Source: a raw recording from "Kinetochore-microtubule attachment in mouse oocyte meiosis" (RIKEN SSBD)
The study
The authors ask how the stability of attachments between kinetochores and microtubules is regulated in space and time during meiosis I in mouse oocytes, looking at Aurora B/C kinase, bivalent stretching and the phosphatase PP2A-B56.

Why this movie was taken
It is one of a set of live recordings of oocytes expressing mNeonGreen-Nsl1, PP2A-B56ε-mNeonGreen or PP2A-B56ε-mNeonGreen-Nsl1. Which one this oocyte had is not recorded. Nsl1 is a kinetochore protein, so the triple fusion was presumably made to place the phosphatase subunit at kinetochores and compare it with the other two. Left: confocal fluorescence, maximum projection of 17 planes 1.5 µm apart; green is the fusion, magenta is H2B-mCherry (chromosomes). Right: transmitted light, middle plane only. Field 30 µm, 0.068 µm per pixel; 150 frames, about 5 min apart, 0 to 744.5 min. Meiotic stage at time 0 is not recorded. Whole-field jumps are probably the microscope re-centring on the chromosomes. Depth is lost in the projection; contrast is fixed for this movie alone, so a weak channel may show mostly background; bleaching is uncorrected.

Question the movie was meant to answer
Where is the green fusion over time, and how do the chromosomes behave through meiosis in an oocyte expressing it?

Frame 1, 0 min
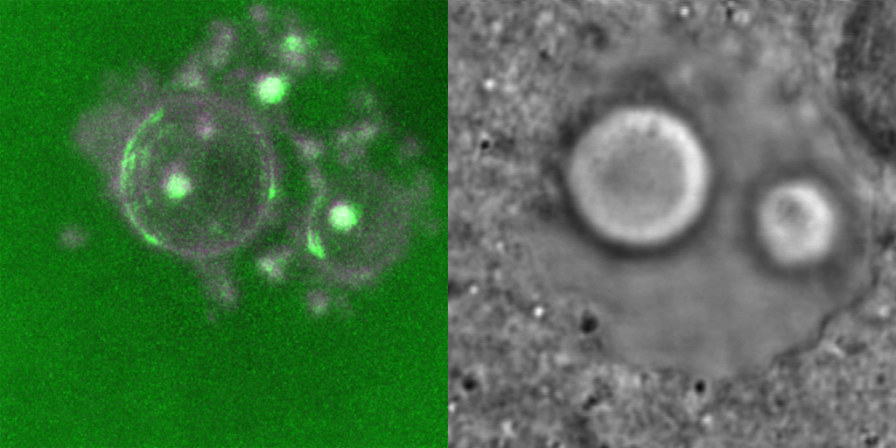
This oocyte is still in prophase I. Its nucleus, the germinal vesicle, is intact: smooth nucleoplasm meets granular cytoplasm at a clear boundary, and two nucleoli, about 9 and 5 µm across, sit inside. Whether release from arrest has begun cannot be seen. H2B-mCherry shows chromatin forming shells around both nucleoli, with further clumps between and beyond them. This resembles the surrounded-nucleolus arrangement which, in other work, marks fully grown, transcriptionally quiet oocytes competent to mature.

The fusion is diffuse throughout the field, slightly weaker over the nucleus than over cytoplasm, but concentrates in arcs on the nucleolar surfaces and in a few round bodies about 2 µm wide that overlap chromatin. The arcs probably lie on perinucleolar heterochromatin, where centromeres cluster. The bodies seem too large for single kinetochores and may be chromocentres or accumulations of expressed protein. Location alone does not identify the construct.

On resumption, Cdk1 activation normally dissolves the envelope and nucleoli, chromosomes condense into 20 bivalents, and an acentrosomal spindle captures their kinetochores. Aurora B/C phosphorylation destabilises attachments; PP2A-B56 opposes it, and stretching bivalents moves kinetochores away from the kinase. Placing phosphatase on Nsl1 would test whether attachments stabilise too early, including incorrect ones. No condensed bivalents or spindle region are visible yet, so this is a pre-attachment baseline.

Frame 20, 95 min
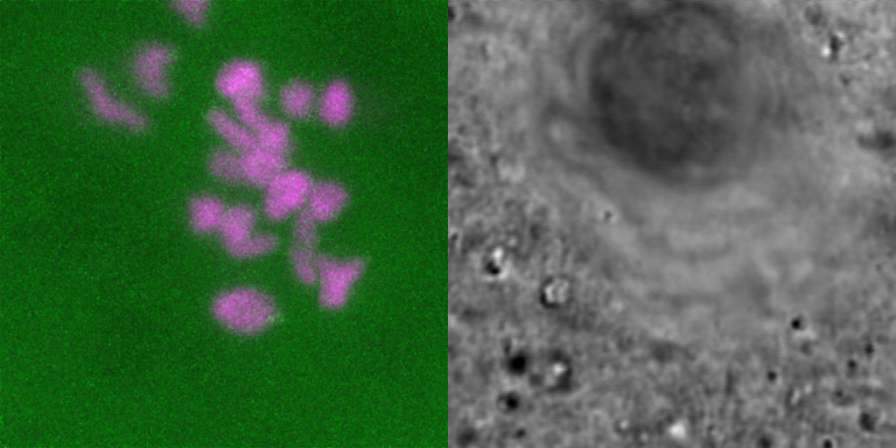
The oocyte has resumed meiosis and is now in prometaphase I. Its envelope and the larger nucleolus, already shrunken, persisted through 40 min but were gone by 45 min, so germinal vesicle breakdown fell within a single 5-minute step, presumably as Cdk1 activity rose. Before that the nucleoli had drawn together. Chromatin left the nucleolar shells, condensed into a crowded ball, and by 65 min began resolving into compact bivalents. These now form a loose, elongated group with several outliers, lying around a granule-poor, faintly streaked region where microtubules are probably assembling into a spindle. No metaphase plate has formed. The dark sphere was already beside the nucleus at the start, so it is not a surviving nucleolus.

The fusion's nucleolar arcs brightened in one frame, at 35 min, then largely dispersed by 40 min, just before the envelope failed; the large bodies faded alongside and were gone by 50 min, making them prophase assemblies rather than kinetochores. Irregular patches stayed among the chromatin until about 65 min and were nearly lost by 75 min; now only a faint spot beside one bivalent stands out. In two sister oocytes filmed the same day, crisp chromosomal dots are already present by this stage, so here the kinetochore pool is weak or below background, and attachment state cannot be read.

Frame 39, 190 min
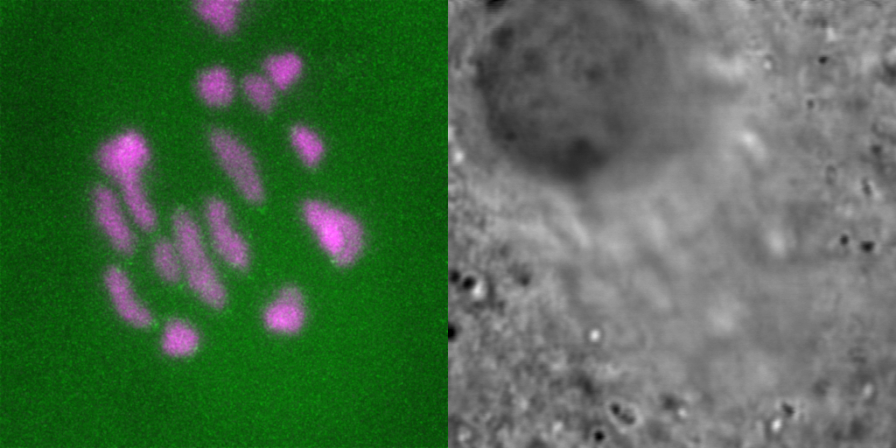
Spindle forces are now probably pulling on many bivalents, so the oocyte is in prometaphase I with attachments forming but chromosomes unaligned. The crowded group first loosened, and by 125-140 min mostly compact bivalents lay scattered around a chromosome-poor centre. One or two were already elongated then; more became rods by 160-175 min. Now several slender rods, the longest about 7 µm, lie nearly parallel, suggesting that homologous kinetochores are being pulled along a shared spindle axis. The granule-poor region has widened, consistent with spindle growth.

Rounder bivalents may be unstretched or seen end-on. The rods are staggered along their common direction rather than gathered in a plate, so tension has come before congression. Stretching began about 2 h after breakdown. A sister oocyte filmed the same day stretches at a similar interval, so nothing marks this as unusually early, although that oocyte's construct is also unknown and is not a proper control.

The fusion reappeared before most of this stretching: at 125-140 min a handful of small specks already lay on the chromosomes. More bivalents now carry them, near the rod tips, where kinetochores should lie, but they remain weak beside the diffuse signal.

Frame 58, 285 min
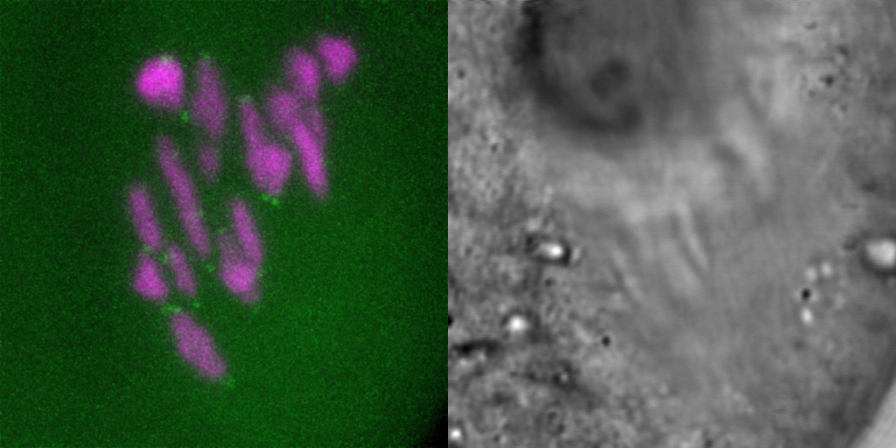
The oocyte is still in prometaphase I: its bivalents are under tension along a common spindle axis but do not hold a metaphase plate. Scattered bivalents drew into a loose, staggered band by about 240 min, and an outlier on one side appears to have joined it. By 270-285 min the group had spread along the axis again, with one stretched bivalent lying well poleward of its neighbours. The longest rod now measures about 8 µm, and faint streaks parallel to the rods in the granule-poor region suggest bundled spindle microtubules.

Pulling without stable centring may mean that opposing forces are unequal, or that some attachments stabilised before congression corrected them. One bright, round bivalent has stayed unstretched or end-on at the group's edge since 205 min.

The fusion now marks clearer specks at rod tips, supporting kinetochore localisation. More protein may have been recruited or expressed, though the falling diffuse signal, possibly bleaching, also improves contrast. In other work PP2A-B56 accumulates at kinetochores as oocytes progress towards metaphase I (PMC7072534), and such slow, weak loading fits an unanchored B56 fusion better than one carrying Nsl1: sister oocytes show dots several times brighter than their diffuse signal within about an hour of the start. Expression level could also differ, so this is a guess.

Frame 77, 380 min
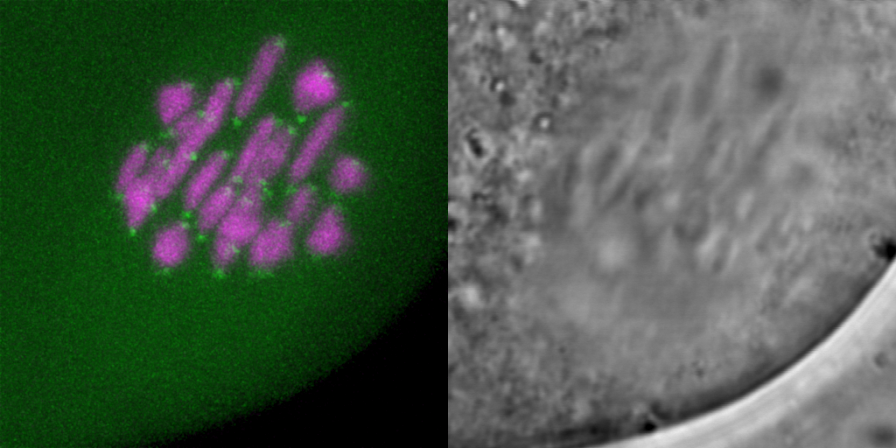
The oocyte is still in prometaphase I about 5.6 h after breakdown: its bivalents are pulled along a common axis but have not aligned. By about 330 min they had drawn together, the poleward one included, and the group's axial spread fell from roughly 22 to 17 µm. They remain staggered at many levels, so they have clustered without congressing to one equator. Clear rods now reach about 6-7 µm, so stretching has not increased.

The rods turned together by about 50° and now lie nearly parallel to the nearby cortex. Much of the turn came while the cortex and dark sphere kept their places, so the spindle rotated within the cell. The group also moved about 6 µm closer to the cortex, perhaps early, actin-driven migration.

Fusion specks now mark many rod tips, sometimes in pairs that may be sister or neighbouring kinetochores. Their brightness above the surroundings has risen by roughly a third to a half since 285 min while the diffuse signal stayed nearly level, so the kinetochore pool is growing rather than merely being unmasked. The persistently round bivalent at the edge still lacks visible elongation and probably lacks full bipolar tension. No homologues have separated, so alignment is failing or delayed, though the construct's role remains unknown.

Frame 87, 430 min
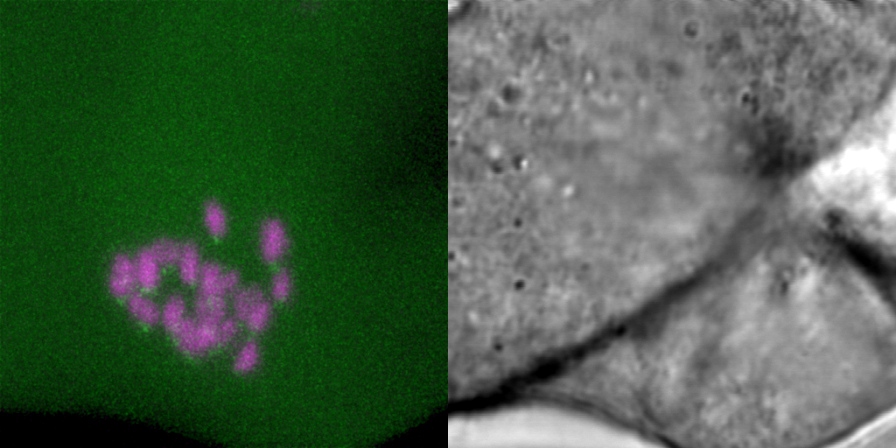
The oocyte has gone through anaphase I and is now extruding its first polar body. Until 415 min the bivalents stayed under tension and staggered, while the spindle turned back by 20-25°, partly undoing its earlier rotation and pointing more obliquely at the cortex. By 420 min homologues had parted into two sets about 11 µm apart, presumably after APC/C activated separase and arm cohesin was cleaved. By 425 min a furrow already marked off a polar-body-like lobe, with the second set at the field edge on the oocyte side.

Anaphase came about 6.2-6.3 h after breakdown, so incomplete alignment did not block progression. In other work the first meiotic division is unaffected by rare misaligned bivalents (PMC3898714); kinetochore phosphatase might also promote checkpoint silencing, but that is a guess.

Each set was loose, with dyads spread along the axis, as staggered starting positions would predict. Only one is in view now, overlapping the furrow in projection, so its assignment to the polar body is likely but not certain. Fusion specks strengthened until 415 min, then lost about a third of their brightness within one 5-minute step at anaphase, abrupt enough to suggest release from kinetochores rather than bleaching alone. No fusion gathers between the separating sets at 420-425 min, unlike in two sister oocytes, where it lights up the midzone within 5-10 min of anaphase.

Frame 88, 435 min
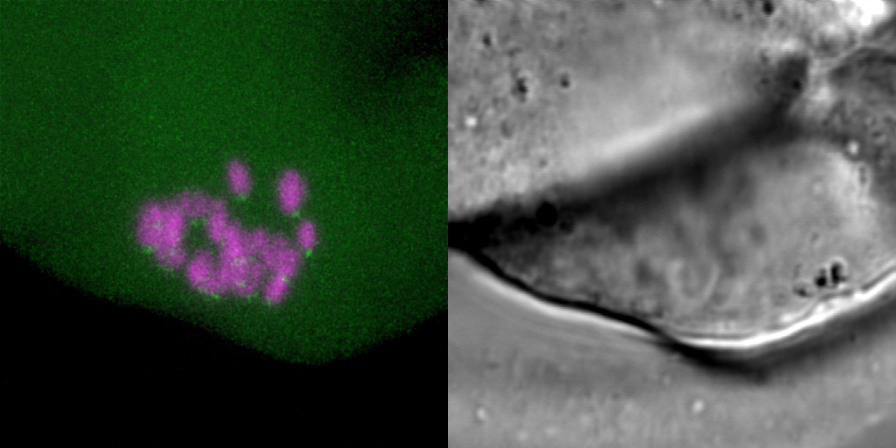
The oocyte is pinching off its first polar body, and the dyads in view probably belong to the polar body. They now mostly overlap the lobe beyond the furrow, whereas at 430 min they straddled it. The lobe's outline also differs greatly, so a shift in focal plane may exaggerate this apparent entry.

Orientation offers a second clue: fusion specks sit on the outward-facing ends of the three dyads nearest the furrow, so kinetochores appear to lead and arms trail. That fits pulling toward the outer spindle pole, with these three lagging, perhaps because their bivalents began far from the equator.

The main group is closing up, the whole set shortening along the spindle axis from roughly 12 to 10 µm. Most dyads can still be told apart, so this looks like late-anaphase convergence on the pole rather than telophase packing. Persistent specks mean some fusion stays at kinetochores after anaphase. The sister set remains out of view, so equal segregation cannot be judged, nor can completed abscission.

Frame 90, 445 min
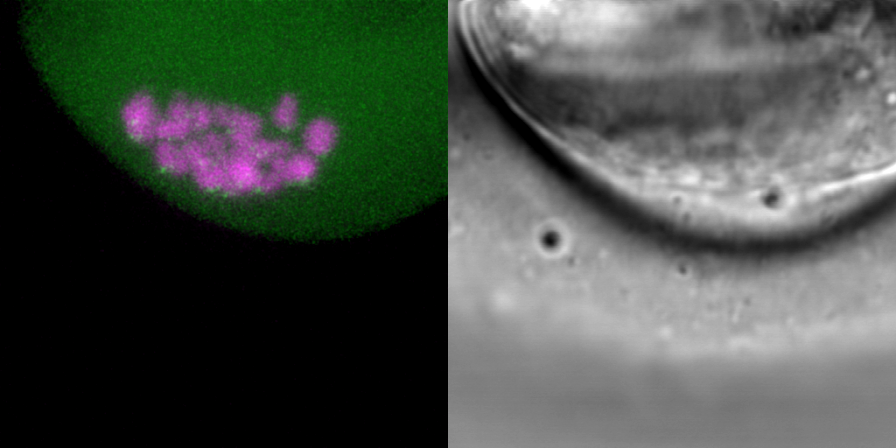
The dyads in the presumed polar body are completing their poleward movement, with the laggards catching up and the set flattening into a plate facing the outer pole. Along the spindle axis the set shortens from about 10 to 8 µm, mostly after 440 min, while it broadens from about 12.5 to 15 µm. The two dyads left near the furrow close most of their gap; only one still stands clearly behind. Kinetochore fibres are probably shortening until staggered dyads reach a common distance from the pole, though tilting of the set in projection could exaggerate the flattening.

Faint fusion specks line the set's outward edge, supporting kinetochore-led movement. Individual dyads remain distinguishable, so this is still late-anaphase gathering rather than telophase packing.

The surrounding lobe now has a smoother, rounder outline, consistent with polar-body rounding, but focus has shifted. The furrow is unclear and the sister set remains unseen, so abscission and equal segregation stay unresolved.

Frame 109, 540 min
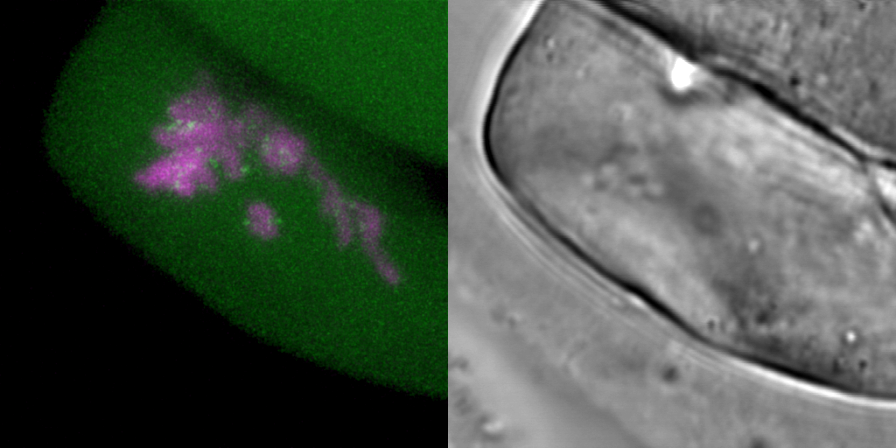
The first polar body is now a distinct cell, and its chromosomes, after packing together in telophase, have scattered. By 460 min the dyads had closed into a plate about 12 × 3 µm against the cortex, presumably as kinetochore fibres finished shortening. They stayed at the cortex through 490 min, arms pointing inward, then moved inside by about 505 min. By 540 min they span about 19 µm, with one dyad isolated and thin strands trailing along the oocyte-facing side.

The chromatin shows no rounded nucleus, so it remains condensed. Spindle remnants may be losing hold, or new microtubules may be pulling unevenly; polar bodies in other work can build spindle-like arrays or degenerate.

The polar body lies flattened between zona and oocyte, and a fusion-poor gap separates the two cells from about 500 min. At 515 min, as the field shifted, two compact H2B-mCherry masses came briefly into view inside the oocyte. They are probably part of its retained set, which supports assigning the followed set to the polar body and shows that the oocyte's chromatin too is still condensed nearly 1.6 h after anaphase. Too little of the set is visible to judge equal segregation, and a residual bridge between the cells could lie out of view. Fusion specks persist on the polar body's dyads, especially the main group, so kinetochores retain it long after anaphase.

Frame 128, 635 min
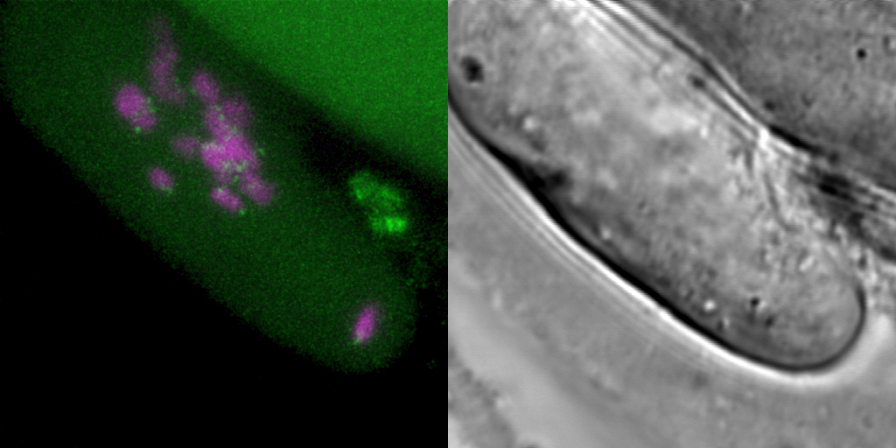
The first polar body shows active cortex and keeps losing order among its chromosomes. A notch on its zona-facing side, visible by 550 min, deepened, and by 570 min an indentation opposite set off an end lobe; by 620 min the notch had relaxed. This resembles a failed second furrow or local actomyosin contraction, since the cell visibly did not divide.

The dyads still look condensed, with no nuclei or clear sister separation. They had parted into two clusters by 565-570 min, then partly regathered by 635 min. One dyad, already apart from the main group at 570 min, moved off from about 600 min: the gap grew from roughly 3 to 9 µm by 635 min as the dyad changed orientation and reached the tip. Loose microtubule attachment or cytoplasmic flow could move it.

Fusion specks remain on dyads. The polar body's diffuse fusion has dimmed by about a fifth since 545 min while the oocyte's has risen by about 40%, suggesting little exchange between them and favouring abscission. The bright cluster, about 4 µm wide, in the intervening gap lacks H2B-mCherry. In two sister oocytes the fusion collects on the anaphase midzone and condenses into a bright ball near the chromosomes; a midbody remnant is therefore possible here, although no midzone signal was seen at anaphase, and a cell fragment or autofluorescence would also fit. It entered view as the field shifted, so its formation was not seen.

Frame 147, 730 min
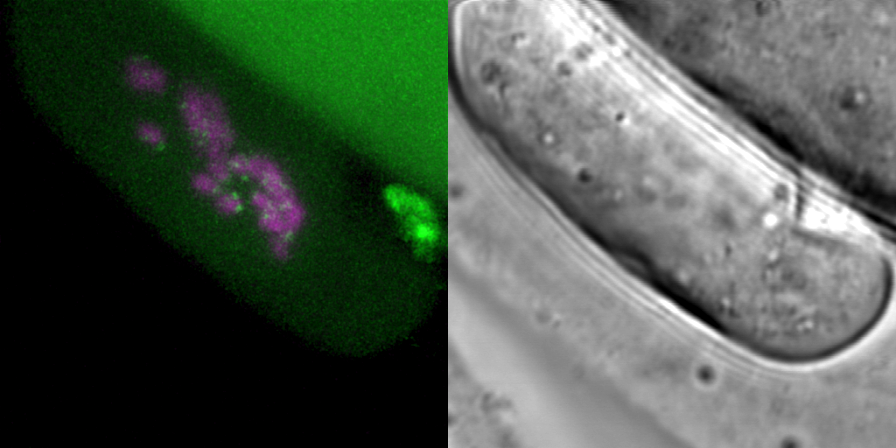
The first polar body has regathered its stray dyad while keeping its chromosomes condensed. The gap between that dyad and the group closed steadily, from about 9 µm at 640 min to 4 µm by 665 min and under 1 µm by 680 min, and the dyad touched the group by 685 min. Such sustained, directed return, at about 0.2 µm per minute, suggests microtubule capture and pulling, although cytoplasmic flow could contribute.

By 715-730 min the main group had opened into a rough ring around a chromatin-poor centre, with several fusion specks on its inner edge. Kinetochores may therefore face a shared microtubule focus, like an aster or a small, disordered spindle; this is a guess from a projection. Two dyads remain apart, and no nuclei or clear sister separation have appeared.

The notch on the zona-facing side deepened again from 680 to 715 min, then largely relaxed without division, which favours repeated cortical contraction over cytokinesis. The polar body's diffuse fusion stays far dimmer than the oocyte's, still consistent with little exchange. The oocyte's own chromosomes are out of view.

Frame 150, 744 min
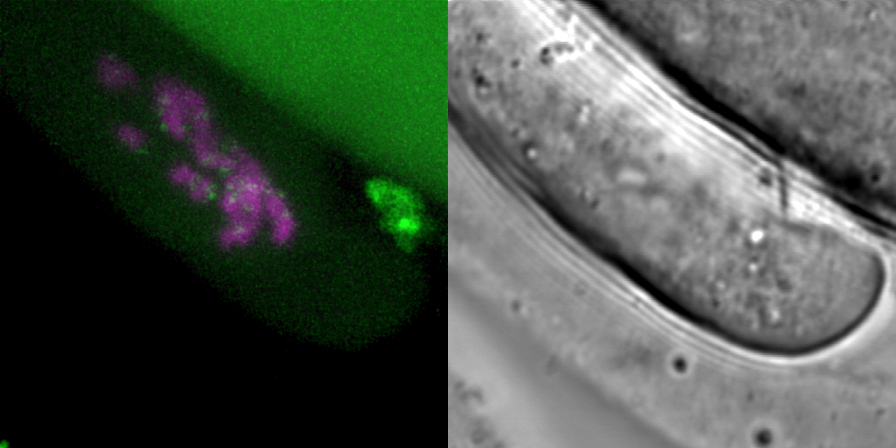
The polar body's dyads are still being rearranged without dividing, and the ring they formed has not lasted. Its chromatin-poor centre was still visible at 735 min, but had largely closed by 740 min. By 744 min the dyads at that end splay into finger-like projections, while the two strays remain apart. Such turnover within 10-15 minutes weakens my idea of a stable shared microtubule focus; short-lived attachments or cytoplasmic flow could explain it, as could rotation of the group in projection.

Fusion specks remain within and along the main group, so some protein is still at probable kinetochores more than five hours after anaphase. H2B-mCherry shows condensed chromatin with no nuclei or clear sister separation. The polar body keeps its shape, and its diffuse fusion remains far dimmer than the oocyte's.

The recording ends with the oocyte's own set unseen, leaving metaphase II arrest and segregation accuracy untested. Nor does localisation identify the construct.

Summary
Meiosis I separates homologous chromosomes by attaching their kinetochores to opposite ends of an acentrosomal spindle. Pulling stretches each bivalent until arm cohesion is released. This oocyte began in prophase with an intact nucleus. Its envelope and last nucleolus disappeared between 40 and 45 min, and compact bivalents were scattered by 125-140 min. Many became rods by 160-190 min, then shared an axis but stayed staggered, with no lasting metaphase plate. The axis turned about 50° by 380 min as the group neared the cortex, then turned back by 20-25° before anaphase. Homologues had parted by 420 min, roughly 6.2-6.3 h after breakdown, and a furrow was present by 425 min. The set presumed to belong to the polar body gathered poleward, with laggards catching up by 445 min, and packed into a cortical plate by 460 min. By 540 min these dyads had scattered inside a distinct polar body. They kept rearranging, still condensed, until 744 min. Part of the oocyte's own set appeared, still condensed, only at 515 min.

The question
Partly answered. At 0 min the fusion is diffuse, with bright arcs on nucleolar surfaces and round bodies near chromatin. The bodies are lost around breakdown. Weak specks return on chromosomes by 125-140 min, mark rod tips by 190 min, grow until 415 min, dim by about a third at anaphase and persist to 744 min. They lead laggard dyads at 435 min. This supports kinetochore localisation from prometaphase onward, though no kinetochore marker confirms it. Three sister oocytes show far stronger dots relative to diffuse signal, early in prometaphase; the slow, weak loading here fits a fusion without the Nsl1 anchor best, but expression could differ. Bivalents stretch without aligning (285, 380 min), yet anaphase and polar-body formation proceed (420-435 min). The movie cannot show whether the fusion caused misalignment, stabilised attachments or produced segregation errors: construct, a defined control, microtubule label and most of the oocyte's sister set are missing.

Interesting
1. *Dyads remain mobile in the polar body.* One strayed about 9 µm by 635-640 min, then returned at about 0.2 µm per minute and rejoined the group by 685 min. Microtubules may still capture kinetochores there. The movement is clear; the mechanism is uncertain, since cytoplasmic flow could contribute. Image labelled microtubules and add nocodazole after extrusion.

2. *Diffuse fusion diverges between sister cells.* From 545 to 744 min the polar body dims by about half, while the oocyte brightens by about 70%. The oocyte's rise cannot be bleaching and may reflect continuing translation of the fusion; depth changes could add to it. I am confident of the contrast, less of the cause. Photobleach one cell, block translation and vary light exposure.

3. *The fusion forms bodies about 2 µm wide in prophase, lost around breakdown.* They may be chromocentre-associated stores or overexpression aggregates whose dispersal depends on Cdk1. Similar bodies were not evident in three sister oocytes, though each movie has its own contrast. Their presence is clear, their nature unknown. Compare expression levels and endogenous protein, co-label centromeres, and hold oocytes in arrest.

